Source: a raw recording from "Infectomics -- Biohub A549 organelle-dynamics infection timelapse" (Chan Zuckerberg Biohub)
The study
Live A549 human lung adenocarcinoma cells carrying fluorescent reporters are imaged over time on Mantis, a correlative label-free and light-sheet microscope. With this marker there are 45 Zika fields (MOI 5, five wells) and 9 uninfected fields (well A2).

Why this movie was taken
It is one field of a systematic collection, not chosen for what it shows. This well received Zika virus at MOI 5. Left panel: fluorescence, green = SEC61B (endoplasmic reticulum), magenta = pAL17 (viral infection reporter). From general knowledge, not the record, sensors of this kind are anchored in the ER and move into the nucleus once the viral protease cuts them. Right panel: label-free phase of the same field, one plane. 57 frames, 30 min apart, from 5 to 33 h after infection (taking the archive's hours post perturbation as the first frame); 0.260 µm per pixel. Frame 9 appears to be the one empty in the archive, shown black. Fluorescence is a projection that may not span the whole cell depth, at gamma 0.7 and fixed contrast; the brightest parts can saturate. Bleaching, drift and focus are uncorrected. Fields of one well may overlap.

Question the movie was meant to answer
Do the ER marker, the infection reporter and the cells' appearance change during this period after Zika infection, and if so when and in which cells?

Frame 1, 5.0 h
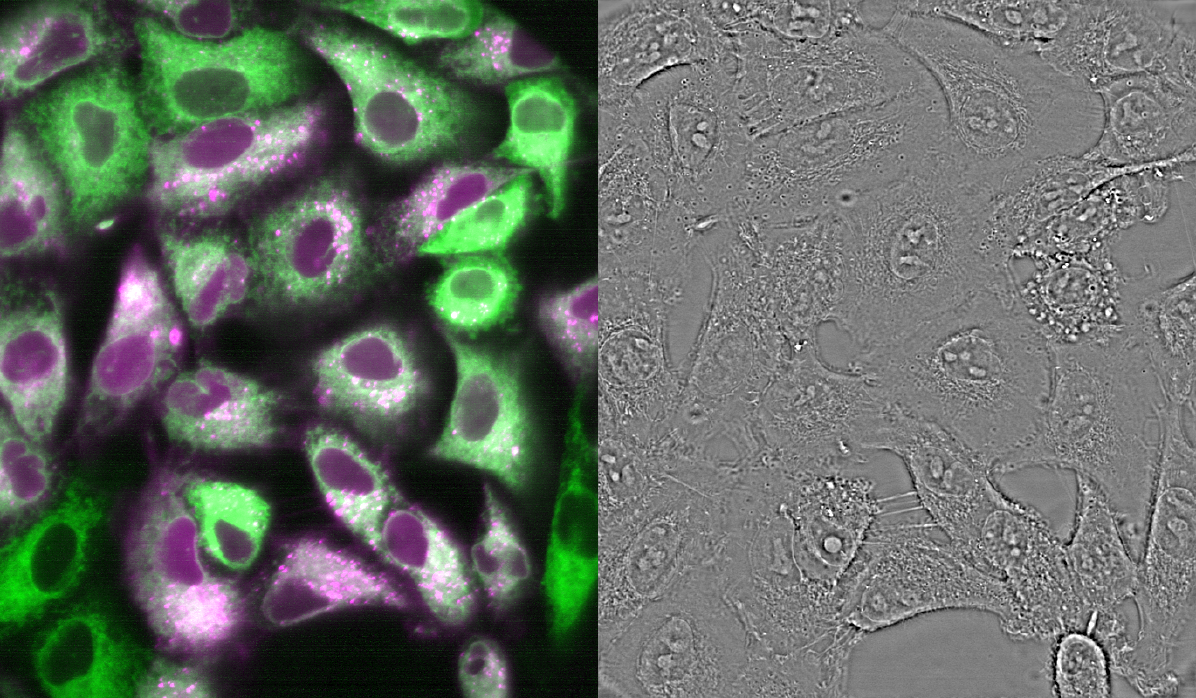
These A549 lung epithelial cells carry SEC61B, a tail-anchored subunit of the ER translocon, which outlines the membrane system Zika virus will use. After entry, the viral RNA is translated at the ER into a polyprotein that NS2B-NS3 protease and host enzymes cut; the virus then remodels ER membrane into replication sites. Published sensors of this kind anchor a nuclear-targeted fluorescent protein in that membrane until the protease frees it (PMC9640912), so the experiment asks which cells reach that stage, when, and what happens to their ER and shape.

At 5 h the ER looks largely ordinary: a fine reticulum fills the cytoplasm, densest around the nucleus and continuous with the nuclear envelope. Most cells are spread and attached, with clear nucleoli in phase; a few are compact and granular, and one at the lower edge is rounded. Reporter already lies in many nuclei, as well as over the ER and in perinuclear puncta, perhaps lysosomes or aggregates. The uninfected well looks the same at this hour, with nuclear reporter about equal to that around the nucleus in both, so this is baseline independent of viral cleavage, and infection must be judged by a rise within each cell. Expression also varies: some cells show SEC61B with almost no reporter and may be unable to report infection. Several nuclei are lobed or folded, which cannot yet be attributed to virus.

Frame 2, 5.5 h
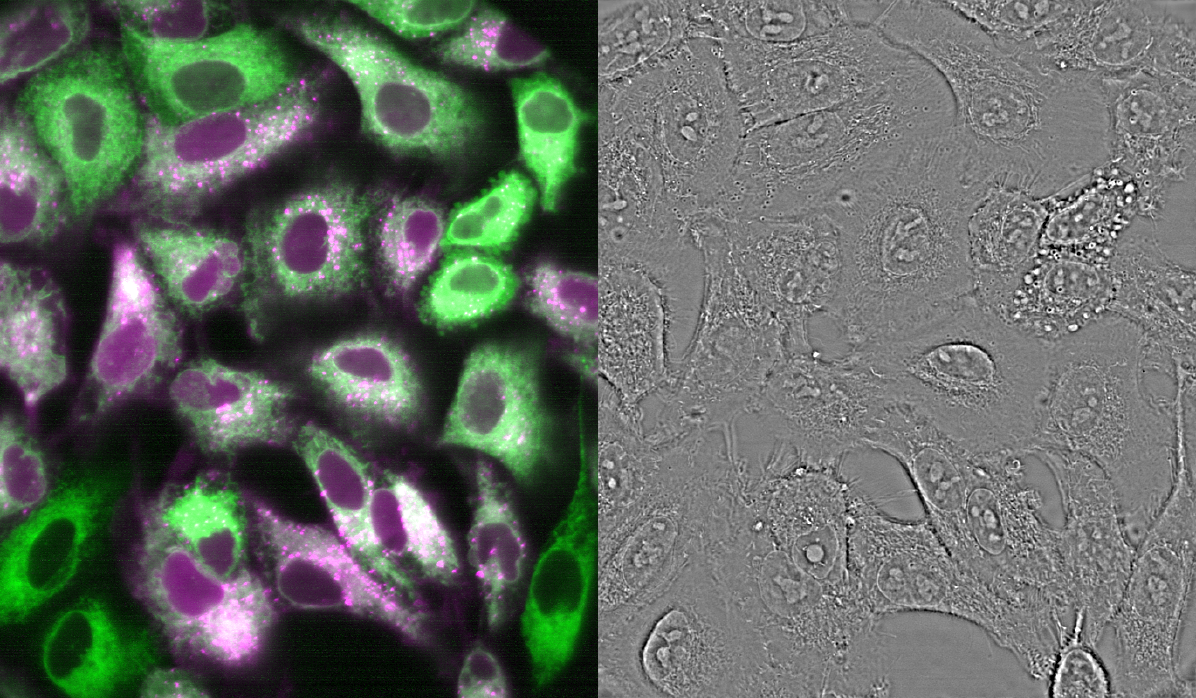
The cells mainly crawl and reshape over this half hour, and nothing yet marks the viral protease becoming active. Nuclei that held reporter at 5 h still hold about the same amount, and the dim ones stay dim, which fits the idea that this signal is baseline.

The ER moves with its cell. In the overlapping spindle-shaped pair, the lower cell now packs SEC61B and reporter into a bright mass beside a narrowed nucleus, while its neighbour's reticulum stretches past it. Thickening as the cell narrows could explain that brightness as well as membrane expansion could, so it is not evidence of viral remodelling.

The two compact, SEC61B-rich cells now lie side by side. The upper one has shortened from a wedge and gained the refractile granules or blebs its partner already had; SEC61B fills the partner's knobbly margin, suggesting blebs containing ER. Their nuclei remain intact, so stress or contractile blebbing is likelier than completed death; attributing it to Zika is premature.

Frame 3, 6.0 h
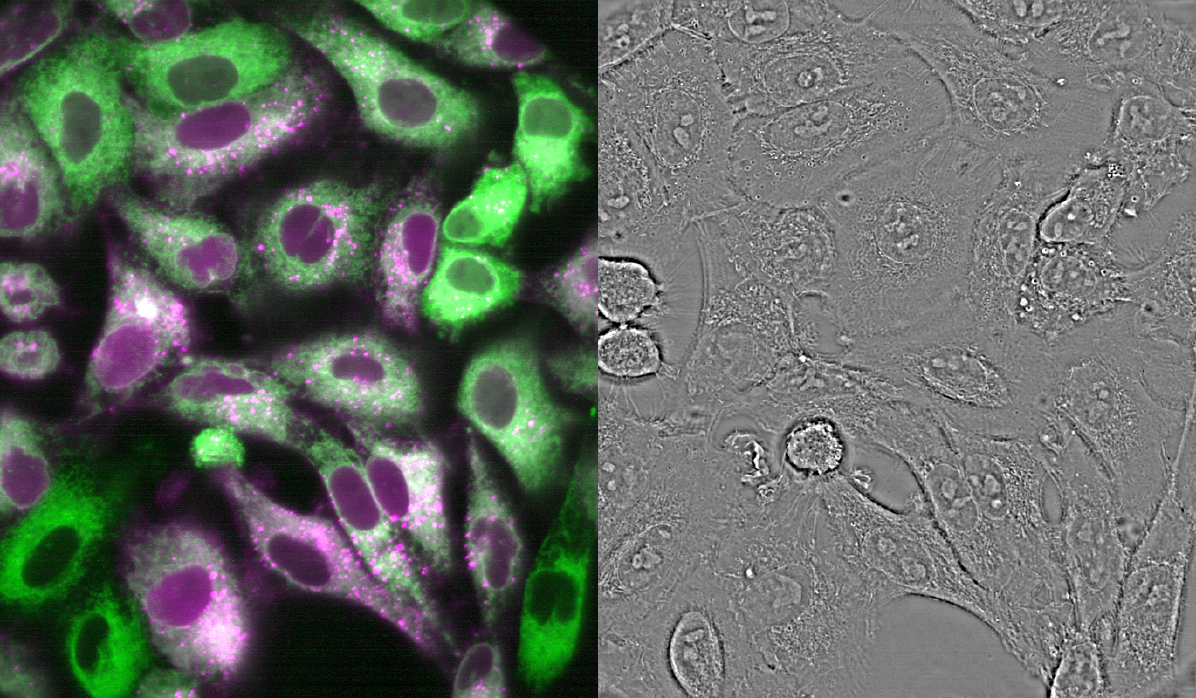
One cell at the left edge has divided. A single spread cell with no distinct nucleus has given way to two equal, rounded, adjoining bodies, each with ER and reporter around unlabelled areas that are probably condensed chromatin. Division this early means Zika exposure has not stopped cycling in every cell.

The SEC61B-rich cell that lay over a larger neighbour has pulled away into a small, rough-surfaced sphere with fine fibres radiating beneath it, and its nuclear reporter is no longer distinguishable. That could be mitotic rounding or the start of detachment and death; later respreading or division would decide.

The blebbing pair is recovering: the upper cell has lost most of its refractile blebs and the lower has fewer, which supports reversible contractile blebbing over death. In the spindle pair, the dense ER mass has spread and dimmed, favouring thickness over viral membrane expansion. Nuclear reporter shows no clear rise in the cells I can follow.

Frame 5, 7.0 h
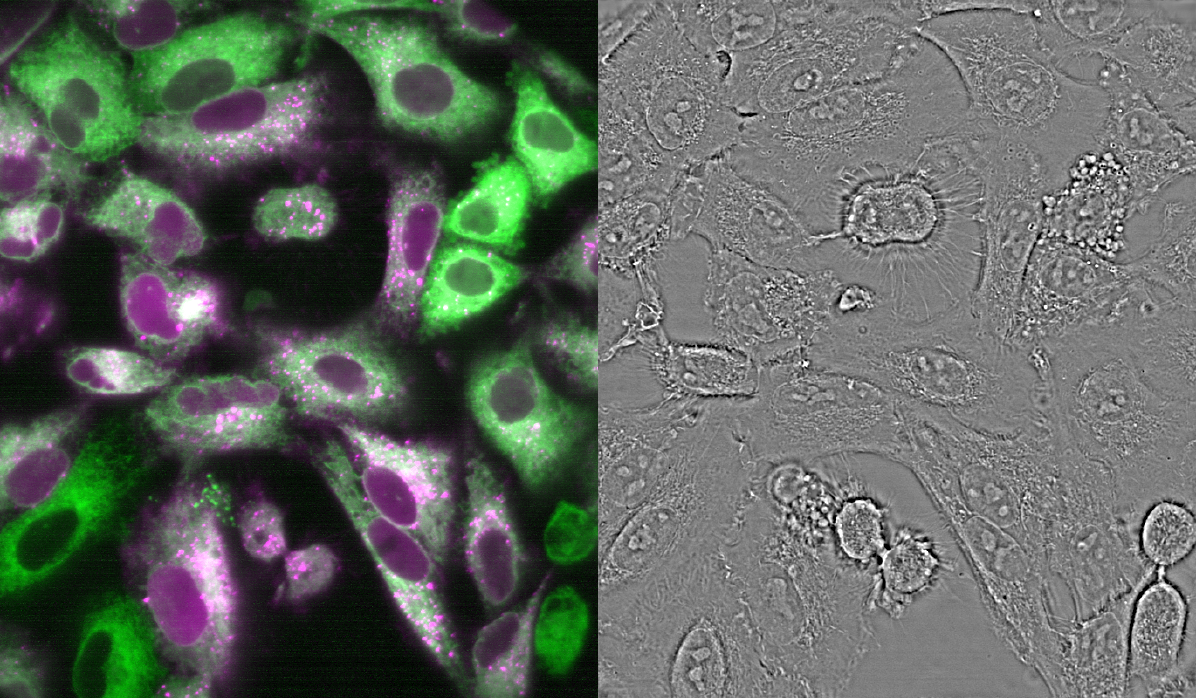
Division and one death dominate this hour. The reporter-bearing spindle cell near the lower centre rounds at 6.5 h, its nuclear reporter giving way to unlabelled, probably chromatin-filled areas, and is two daughters by 7 h. The SEC61B-rich, reporter-poor cell at the lower right does the same, its daughters still joined by a bridge. A central cell has now rounded on retraction fibres and lost its nuclear outline, probably entering or in mitosis.

The left-edge daughters have respread, with reporter back in small, lobed nuclei by 6.5 h. Rapid re-import probably explains this, so a post-mitotic nuclear gain need not mean viral cleavage, and some lobing follows division.

The small SEC61B-rich sphere breaks into clumps, then scattered puncta beside refractile blebs: death, probably apoptotic, rather than mitosis. No reporter rise preceded it, so Zika cannot be blamed. Calling the blebbing pair recovered was premature, since the upper cell blebs heavily again around an intact nucleus. Non-dividing cells show no clear nuclear reporter rise.

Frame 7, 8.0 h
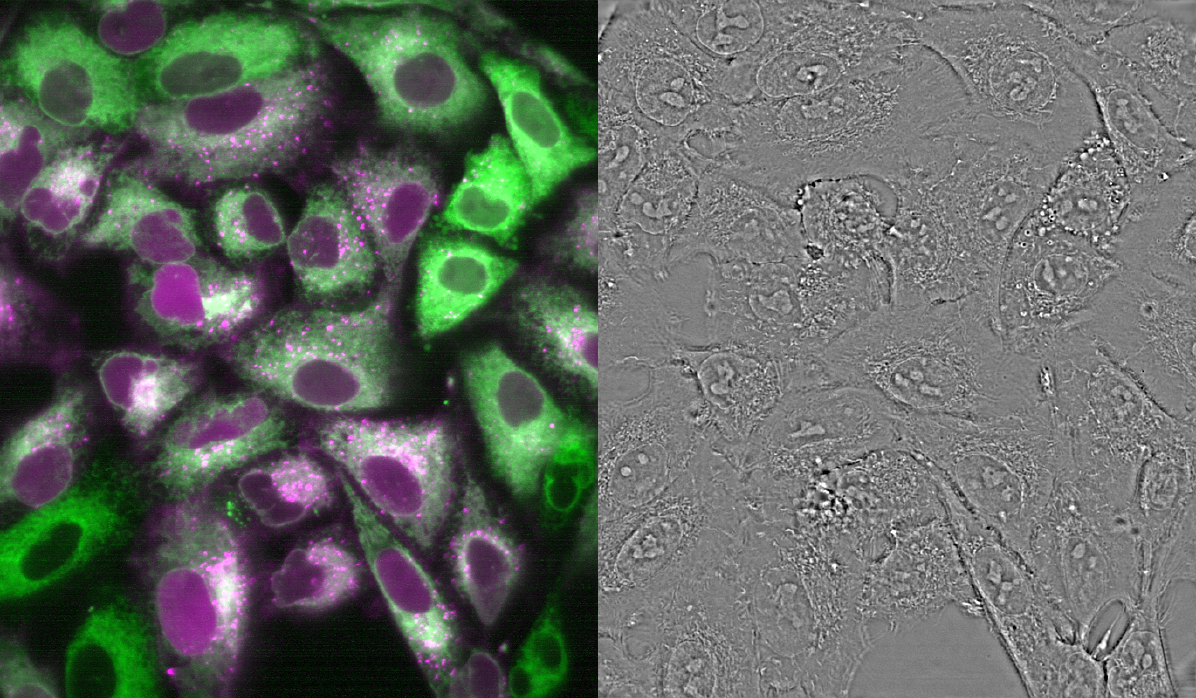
The central rounded cell completes division, confirming mitosis: by 7.5 h two daughters have reformed SEC61B-lined nuclei, and by 8 h these are larger and the cells are spreading. Reporter is already inside both nuclei at 7.5 h, probably re-imported as the envelope closed, so their nuclear signal need not mean viral cleavage.

The lower-central daughters also flatten, gathering ER and reporter puncta beside deeply lobed or indented nuclei. Similar juxtanuclear masses persist in two left-central cells I did not see divide, one with the strongest nuclear reporter here. Flaviviruses can cluster ER this way, but these daughters show that post-mitotic organisation can look alike, so those two are only candidates to follow. The strong nucleus holds about a quarter denser reporter than at 5 h, while most other non-dividing nuclei have faded by a third or so. Because its cell rounded up meanwhile, this is only a hint of cleavage.

The SEC61B-rich, reporter-poor daughters have respread without obvious nuclear reporter. The upper blebbing cell loses most blebs again by 8 h with its nucleus intact, supporting recurrent contractile blebbing. Remnants of the dead cell still lie by one daughter.

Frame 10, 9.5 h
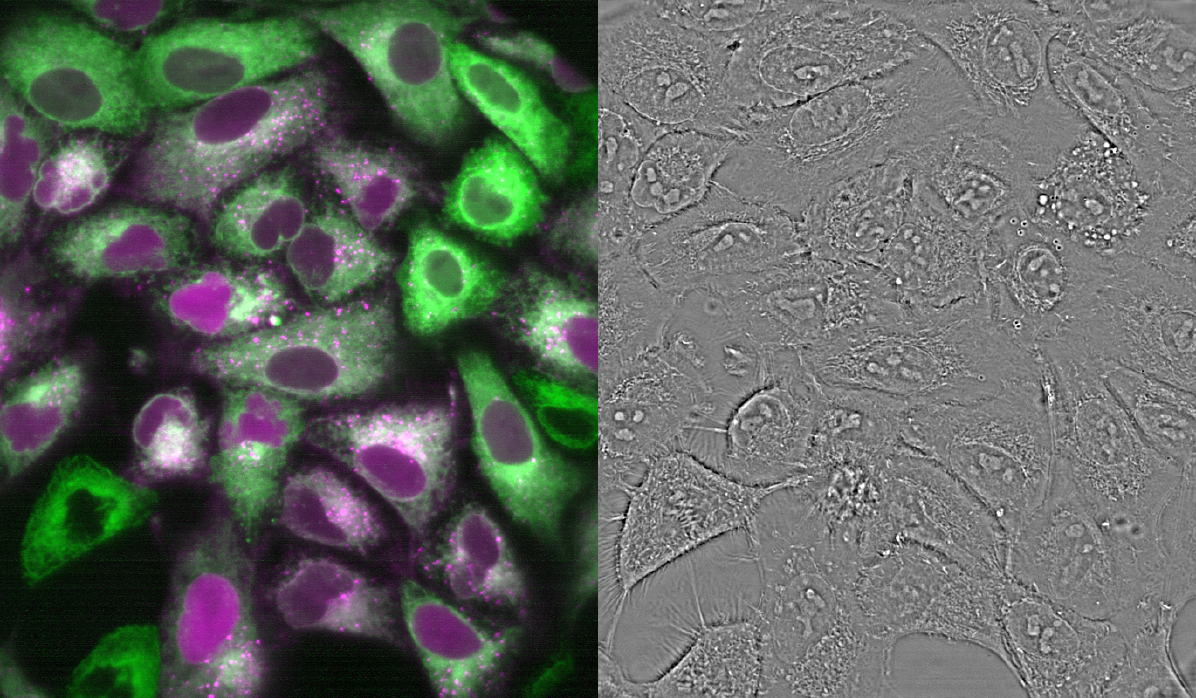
Two SEC61B-rich, reporter-poor cells at the lower left are probably entering mitosis. By 9.5 h they have drawn in, leaving retraction fibres, and the smooth dark nuclei of 8.5 h have become ragged gaps in the ER. In the more complete cell, nucleoli give way to rod-like central texture, possibly condensed chromosomes. Rounding and division would confirm this; stress retraction is the alternative.

The left-central cell with a folded, elongated nucleus changes most: its nucleus broadens, then crumples by 9.5 h as ER shifts into a tail on one side. Its denser nuclear reporter may reflect compaction rather than cleavage. That tail reaches the dead cell's remnants, where most SEC61B puncta disappear while refractile debris persists; engulfment is possible, but unproven.

One juxtanuclear-mass candidate contracts, so its denser ER may just be thicker. The strongest reporter nucleus keeps gaining slowly, now about an eighth denser than at 8 h without shrinking, while dim nuclei such as the central spindle cell's fade. That is the best hint so far of sensor cleavage, though only in one cell. The blebbing pair separates: the upper cell's blebs return, while the lower loses its granules.

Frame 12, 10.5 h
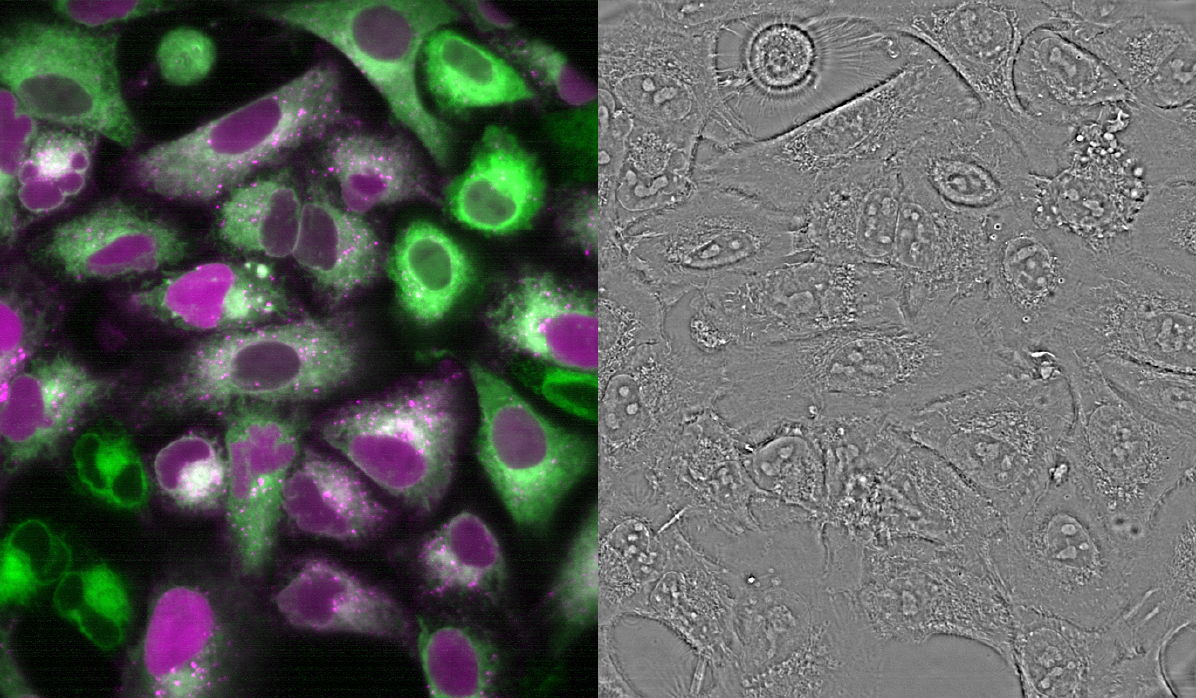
Division again dominates this interval, this time in reporter-poor cells. The upper of the two SEC61B-rich cells at the lower left splits: by 10 h two smaller cells occupy its place, so the earlier retraction was mitosis. By 10.5 h both have ER-lined nuclei, the inner daughter's in two lobes around a central ER mass. The lower cell shows a similar arrangement, but I cannot see whether it divided. Because these cells carry almost no reporter, nuclear lobing and juxtanuclear ER clearly need no detectable sensor cleavage.

A low-reporter cell at the top loses its clear nuclear outline by 10 h, then rounds into a sphere on retraction fibres by 10.5 h. Mitosis is likely, though a similar sphere earlier died.

The juxtanuclear-mass candidate's nucleus curves around its ER. The strongest reporter nucleus broadens yet stays slightly denser, so its total reporter grows, which flattening cannot explain; protease activity there is now likely. The lower-central daughters' nuclei also begin to gain, though they are still reshaping after mitosis. SEC61B-rich globules collect beside the strong nucleus and could be ER aggregates or engulfed debris.

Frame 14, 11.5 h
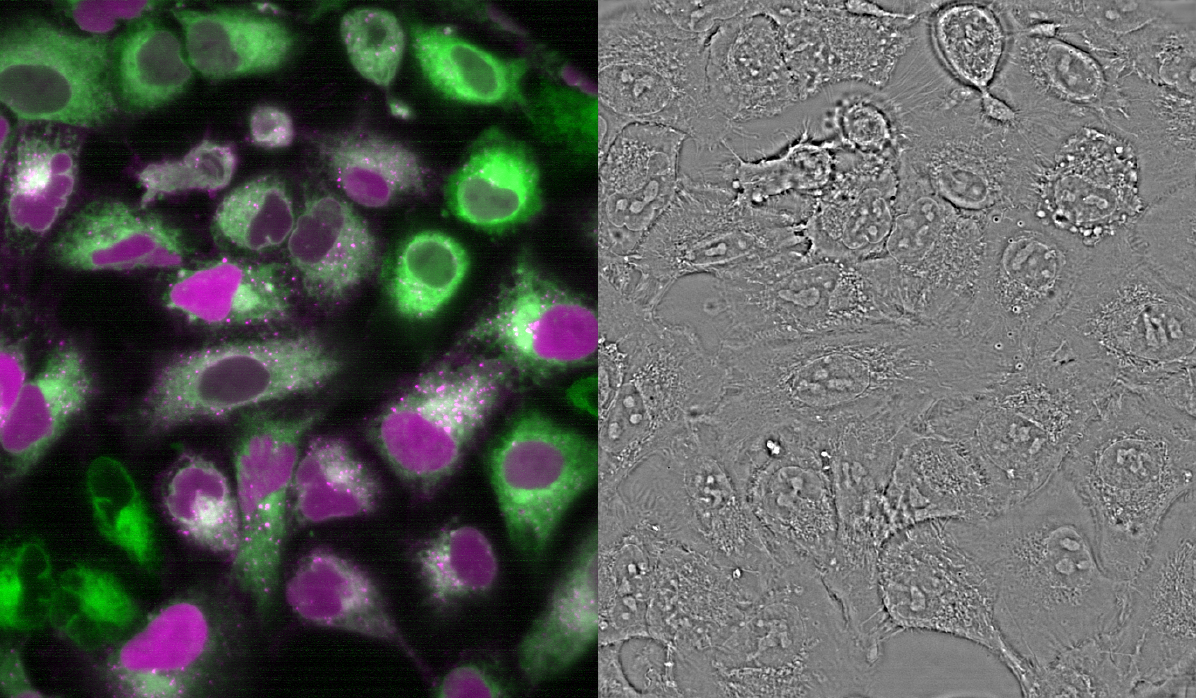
Nuclear reporter now begins to rise in several cells, the first sign that viral protease activity is spreading through the field. In the large reporter-bearing cell above the lower-central daughters, nuclear reporter climbs by about a quarter between 10.5 and 11.5 h as the nucleus enlarges and the reporter around it falls; one lower-central daughter gains as much. Spreading nuclei should dilute their contents, so release of ER-held sensor explains this better than compaction. About a third of nuclei now hold at least twice the reporter around them, against one in six at 9.5 h, whereas nuclei in the uninfected well only fade.

Mitosis continues at the top. The sphere seen at 10.5 h splits: by 11 h two daughters with clear nuclei occupy its place, and by 11.5 h they have flattened, so it was not dying. Below it, a spindle-shaped, reporter-bearing cell spreads its nuclear reporter through the cell by 11 h, except for gaps probably filled by chromatin, as expected when the envelope opens. By 11.5 h two small bodies replace it, probably daughters, though their blebbing leaves death possible. A third cell retracts into a teardrop and loses its distinct nucleus, probably entering mitosis.

The globules beside the strongest reporter nucleus shrink or disperse, favouring transient material over growing viral ER.

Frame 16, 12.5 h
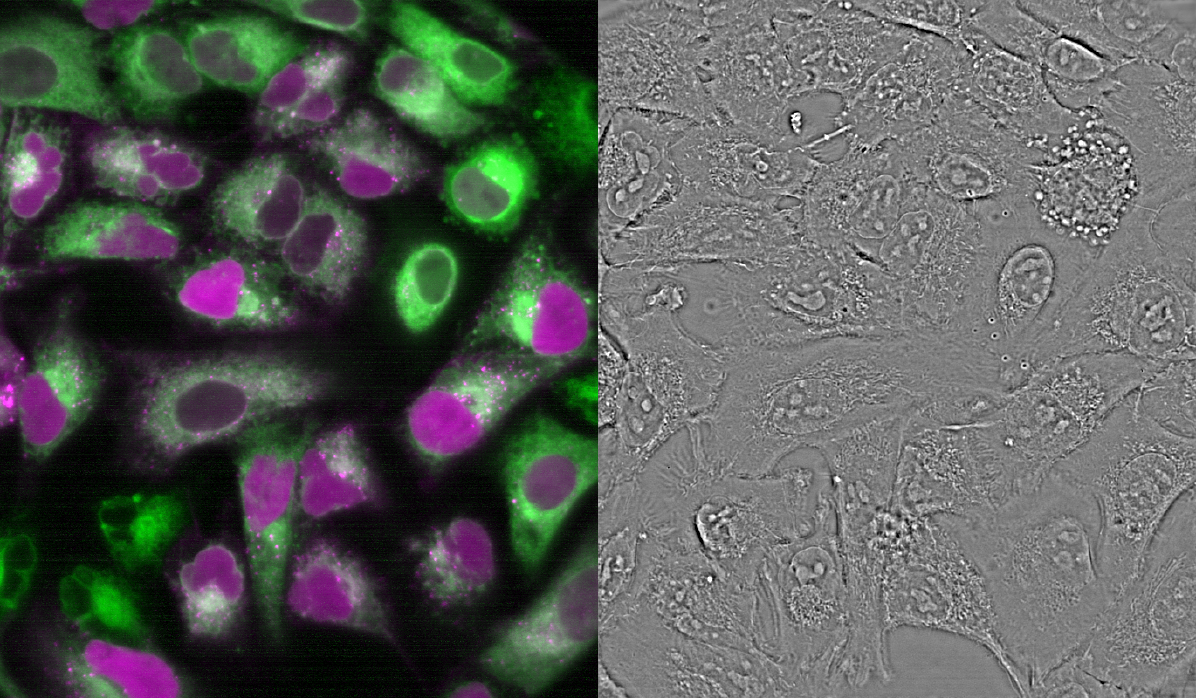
The nuclear reporter rise that began near 10.5 h continues. The large cell above the lower-central daughters gains again, from 11.5 to 12.5 h, in a nucleus that is still enlarging, and both lower-central daughters gain while their ER stays gathered beside indented nuclei. Cleavage of ER-held sensor explains this best, since uninfected nuclei are fading at this hour. The large central spindle cell's nucleus stays dim, so protease activity remains undetected there, and the two sisters from the 7 h central division also stay dim: the cells are not in step.

Both divisions at the top finish, and their daughters rebuild nuclei quickly. The small blebbing bodies at 11.5 h were daughters, not dying cells: by 12 h both have spread and hold reporter in ER-lined nuclei, which become strongly multilobed by 12.5 h. Because the reporter returns within one frame, re-import after the envelope closes explains it better than new cleavage. The teardrop cell splits into two knobbly bodies by 12 h. By 12.5 h these have flattened into cells with only faint nuclear reporter, so daughters seem to keep roughly their mother's reporter level.

The upper blebbing cell becomes covered in refractile vesicles and gathers ER on one side of its intact nucleus, probably renewed stress. A reporter-poor lower-left cell contracts around distorted ER; mitotic entry or stress could explain this.

